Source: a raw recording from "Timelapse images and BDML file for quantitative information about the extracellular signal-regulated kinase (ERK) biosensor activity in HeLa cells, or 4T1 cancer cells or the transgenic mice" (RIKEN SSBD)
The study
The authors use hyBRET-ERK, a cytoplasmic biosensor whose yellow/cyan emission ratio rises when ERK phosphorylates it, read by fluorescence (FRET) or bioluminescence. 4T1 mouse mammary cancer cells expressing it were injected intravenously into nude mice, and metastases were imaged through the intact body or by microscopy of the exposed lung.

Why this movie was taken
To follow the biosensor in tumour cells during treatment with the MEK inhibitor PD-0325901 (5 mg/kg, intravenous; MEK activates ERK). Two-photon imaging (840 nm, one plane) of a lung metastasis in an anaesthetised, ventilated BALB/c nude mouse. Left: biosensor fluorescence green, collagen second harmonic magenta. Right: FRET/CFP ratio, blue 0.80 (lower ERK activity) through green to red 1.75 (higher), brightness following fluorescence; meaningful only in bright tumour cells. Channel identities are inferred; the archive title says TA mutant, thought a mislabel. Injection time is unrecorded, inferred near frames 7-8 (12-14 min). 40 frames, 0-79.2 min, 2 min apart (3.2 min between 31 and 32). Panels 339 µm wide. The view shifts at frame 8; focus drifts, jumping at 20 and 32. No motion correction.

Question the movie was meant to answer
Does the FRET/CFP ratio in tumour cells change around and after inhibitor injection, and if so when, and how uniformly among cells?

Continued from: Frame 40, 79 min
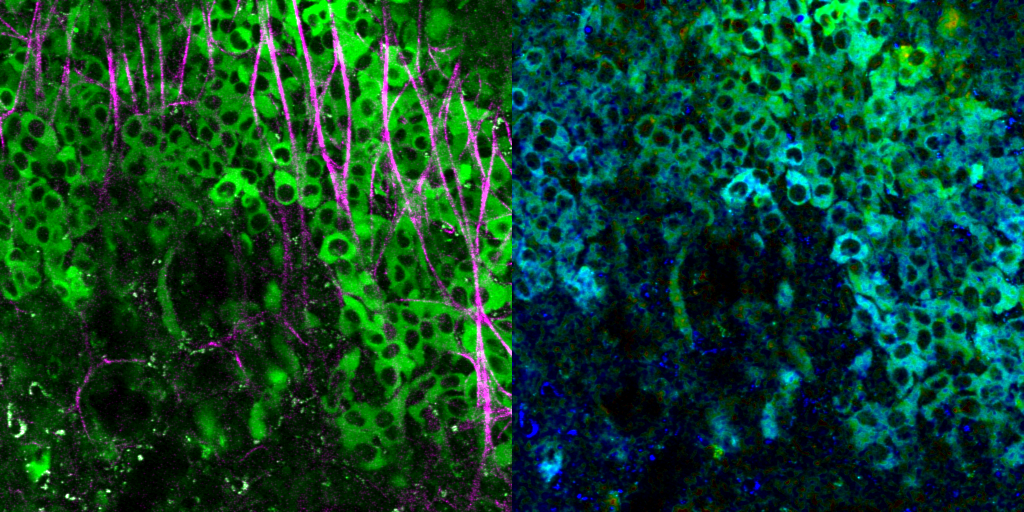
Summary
In 4T1 metastasis cells, growth-factor and RAS-RAF input drives MEK to phosphorylate ERK; active ERK phosphorylates hyBRET-ERK and raises FRET, while phosphatases reverse it. From 0 to 12 min, the packed tumour cells kept intermediate to high ratios (median about 1.50), highest in the interior, with a few persistently low cells. A small shared dip appeared at 14 min; the ratio then fell to 1.42 by 16 min, 1.25 by 24 min and 1.15 by 35 min, slowing smoothly like a single decay with a time constant of about 13 min. Margin and interior fell at the same pace. The tail flattened by about 50-60 min, and the tumour stayed low (about 1.07) to 79 min without coordinated recovery; matched cells kept their outlines and biosensor. This fits MEK blockade by PD-0325901, with phosphatases removing existing phosphate and enough drug remaining to hold MEK down. The lung shift at 14 min and focus changes at 39 and 63 min changed which cells were sampled but scarcely changed the overall ratio.

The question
Yes, the FRET/CFP ratio falls. Timing is answered clearly: tumour cells are steady at 0-12 min, the decline begins at about 13-14 min, half of it is complete by about 22 min and four fifths by about 34 min, and the low level lasts to 79 min. The onset coincides with the inferred injection (12-14 min), so the true lag is unknown. Uniformity is answered fairly well for small groups of cells: every 13 µm patch that could be followed fell by at least 0.25, mostly 0.31-0.55, and most reached half their fall between 19 and 25 min, with no dependence on distance from the margin. A small upper-right interior region stays higher, mainly because it started higher. The solitary parenchymal cell falling stepwise at 16-24 min, and the near absence of steps at the focus jumps, make focus drift an unlikely cause. Without vehicle or recorded injection time, the movie cannot prove the drug caused it. Overall: timing and spread yes, single-cell uniformity and cause partly.

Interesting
1. Interior tumour cells lost ERK activity as early as margin cells. Other drugs can be distributed very differently: doxorubicin falls off steeply with distance from vessels in tumours (PMC2770566). Here a small, rapidly spreading inhibitor, or vessels throughout the mass, could explain the shared timing, which is fairly certain. The interior read about 0.16 above the margin before and about 0.08 above it after, so part of that gap survives inhibition and may be optical or background, such as depth-dependent loss of cyan light. Test with labelled vessels, fluorescent inhibitor, z-stacks and phospho-ERK staining.

2. The elongated cell along the alveolar wall fell too, but by less: roughly 0.2 between comparable planes, against about 0.4 in the tumour. It could be tumour with lower starting ERK activity, or a cell whose thin, dim signal is diluted by collagen and autofluorescence. A fall at all favours the biosensor; its identity remains uncertain. Test with a tumour-specific nuclear label, host-lineage markers and a sensor-free tumour control.

3. A group near the right-hand margin read low throughout baseline, beside higher neighbours, yet still fell from about 1.33 to 1.01. Its sensor therefore works and carried MEK-dependent signal; stable differences in RAF-MEK input or phosphatases could set it lower. It also ended below its neighbours, so part of the offset may not be ERK. Test with a non-phosphorylatable sensor and single-cell phospho-ERK staining.

